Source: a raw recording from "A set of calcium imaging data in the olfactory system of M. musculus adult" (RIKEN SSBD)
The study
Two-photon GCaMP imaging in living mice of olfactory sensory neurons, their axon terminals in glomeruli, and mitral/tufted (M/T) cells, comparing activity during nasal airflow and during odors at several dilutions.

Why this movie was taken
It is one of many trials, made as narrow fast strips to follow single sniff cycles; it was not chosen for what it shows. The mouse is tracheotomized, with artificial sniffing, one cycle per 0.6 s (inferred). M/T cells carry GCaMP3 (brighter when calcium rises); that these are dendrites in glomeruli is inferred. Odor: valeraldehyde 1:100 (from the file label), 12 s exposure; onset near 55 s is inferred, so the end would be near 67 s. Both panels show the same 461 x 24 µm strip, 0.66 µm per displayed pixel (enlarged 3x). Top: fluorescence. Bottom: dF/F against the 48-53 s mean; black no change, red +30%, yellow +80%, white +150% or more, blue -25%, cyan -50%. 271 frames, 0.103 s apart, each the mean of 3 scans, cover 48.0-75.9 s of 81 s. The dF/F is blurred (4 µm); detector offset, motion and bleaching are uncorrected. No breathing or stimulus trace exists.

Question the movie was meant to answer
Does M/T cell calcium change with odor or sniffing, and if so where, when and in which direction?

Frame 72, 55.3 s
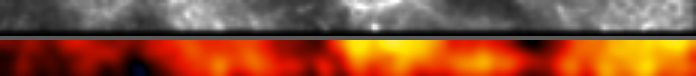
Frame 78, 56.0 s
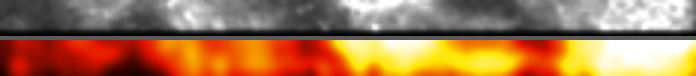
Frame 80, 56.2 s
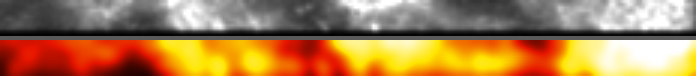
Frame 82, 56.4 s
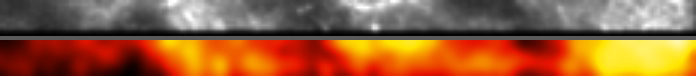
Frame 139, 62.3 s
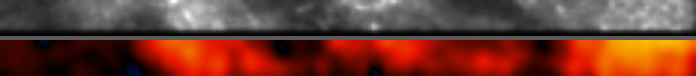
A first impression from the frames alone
Sniff phase of one tuft lags by about 0.14 s during odor, then slides to near antiphase after odor. Seen, with timing from the full-rate notes: the tuft rises and falls about 0.14 s after mid-strip throughout the odor. After offset its pulses come about 0.2 s later still in the 0.6 s cycle, nearly opposite to mid-strip's faint ripple. Established: onset latency within a sniff depends on glomerulus and usually lengthens as concentration falls. Inference: the shift could be a live readout of falling odor concentration, giving latency coding within one trial. Alternatively, the tuft may be excited when mid-strip-driven inhibition is weakest. The two predict different things: a gradual slide versus an abrupt jump in phase.

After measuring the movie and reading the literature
One glomerulus flips sniff timing after odor ends
When the odor stops, one glomerulus in the mouse smell center keeps pulsing with the artificial sniffs for about six seconds, but its pulses move about a third of a cycle later, so that they fall opposite to the faint airflow pulses of its neighbor, in 4 of 4 trials of one field; why is untested.

No test of cause is possible here: there is no input imaging, other dilution, sniff trace or odor trace. What follows is one tuft in four trials of one field, odor and dilution.

During artificial sniffing the glomeruli pulse once per 0.6 s. Under valeraldehyde the tuft left of mid-strip peaks 142, 172, 176 and 159 ms after mid-strip in trials 11-14. After odor it peaks 335, 297, 312 and 337 ms after it, near half a cycle, in 4 of 4. Mid-strip itself moves 44-87 ms later, so the tuft's own shift is about 190-240 ms. Meanwhile mid-strip and the right glomerulus fall to or below baseline, while the tuft brightens for one to two seconds and fades over about six.

Could processing make this? The movie gives 3-scan means, a smoothed gray panel, clipped whites and an excerpt of the recording. The clock is steady. A fixed-phase ripple on the real trend gives at most 26 ms of false shift. Never-saturated pixels give 190-239 ms, odd or even frames alone 184-245 ms, and 47 of 48 strong blocks within the tuft shift alike. Registration ripple is small. Averaging blurs waveform shape, so excitation and inhibition cannot be separated by it.

'Slide' is largely right but fast. A phase model checked on simulations prefers a time constant of 0.15-0.6 s in three trials, with an instant jump only 3-4% worse in two of them; trial 13 is undecided. A drift of 3-19 ms/s follows. I withdraw my cross-fade claim.

The concentration reading predicts later pulses and a fast slide, but not brightening after offset (4 of 4), nor the lag that grew before offset in two trials. At matched brightness the phase still differs (median 156-235 ms), so brightness alone does not set it. I lean, at about 40%, to a rebound with its own late timing.

Inhibition from airflow-driven neighbors fits the near-exact antiphase. Against it, the tuft's pre-odor phase is late in only two trials, and the tuft's second half is near airflow phase before odor in all four yet also turns late. A change of cell type is weakened because the same blocks carry both rhythms (r 0.92-0.98).

Nearest opened paper is PMC13066794, on post-odor glomerular activity in mice. I found no sniff-phase reversal after offset in print. The likely source, Iwata et al. 2017, could not be opened and may plot this field.

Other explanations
1. Falling residual odor lengthens latency (first reader; about 30%). For: later phase; fast slide with time constant 0.15-0.6 s fits best in 3 of 4; drift continues, T1 +3 to +19 and T2 +17 to +36 ms/s. Against: T1 brightens as odor should fall in 4 of 4 (unless strong odor had suppressed it); lag grows before offset in 2 of 4; threefold dilution delays M/T responses by a median of 2.9 ms in awake mice.

2. Airflow-driven inhibition from neighbors carves the rebound (about 25%; one possible timing mechanism for the favored rebound, counted separately as the sole cause). For: post-odor lag within 37 ms of exact antiphase in 4 of 4; T1 pre-odor lag also late in 2 of 4 (373, 307 ms). Against: T1 pre-odor lag is 76 and 6 ms in the other 2; T2 before odor is within 63 ms of M in 4 of 4 yet also turns late; ripple grows relative to mean elevation as it decays (5.6 of 36% to 4.4 of 9%, main); waveform asymmetry undecided.

3. Different mitral or tufted dendrites dominate after odor; they lock to different phases (PMC7378796). About 5-10%. Against: blocks with strong odor ripple are those with strong post-odor ripple (r 0.92-0.98) and shift alike; intermingled dendrites could still hide this.

4. Sniff timing, trend, motion, saturation or frame averaging: under 3%.

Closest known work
Nearest opened: PMC13066794 (passages read). Same: mouse glomerular M/T dendrites stay active after odor, with OFF patterns anticorrelated with ON. Differs: population patterns; the passages found give no phase within the sniff. Left as new: a sniff-phase reversal of one glomerulus after offset.
PMC6397952 (passages read): some M/T cells respond to concentration decrements. Differs: read by spike count per sniff.
PMC4672005 (passages read): dilution and adaptation delay M/T peaks. Same direction; far smaller, no post-odor phase.
PMC7378796 (passages read): mitral and tufted cells lock to different sniff phases.
PMC8059884 (passages read): glutamate latency differs by glomerulus and odor, some responses outlast odor; no post-odor reversal in the passages read.
PMC12506969 (passages read): summarizes Iwata 2017 as glomerulus-specific airflow oscillation needed for phase coding.
PMC3610170 (passages read): sniff bursts can fake offset responses; unlikely here with a fixed clock.

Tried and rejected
Trend subtraction, sniff-period change, motion, saturation and frame sampling as causes. Slow slide over seconds: worse in 3 of 4, undecided in trial 13. Instant jump: 29% worse in trial 14, 3-7% worse in the others. My own earlier claims that amplitude dips show a cross-fade, and that the change is a switch rather than a slide, are withdrawn. Waveform asymmetry did not separate excitation from inhibition. Bright-spot centroid dropped as a motion marker because background contaminates it. Ten searches found no sniff-phase reversal after offset.

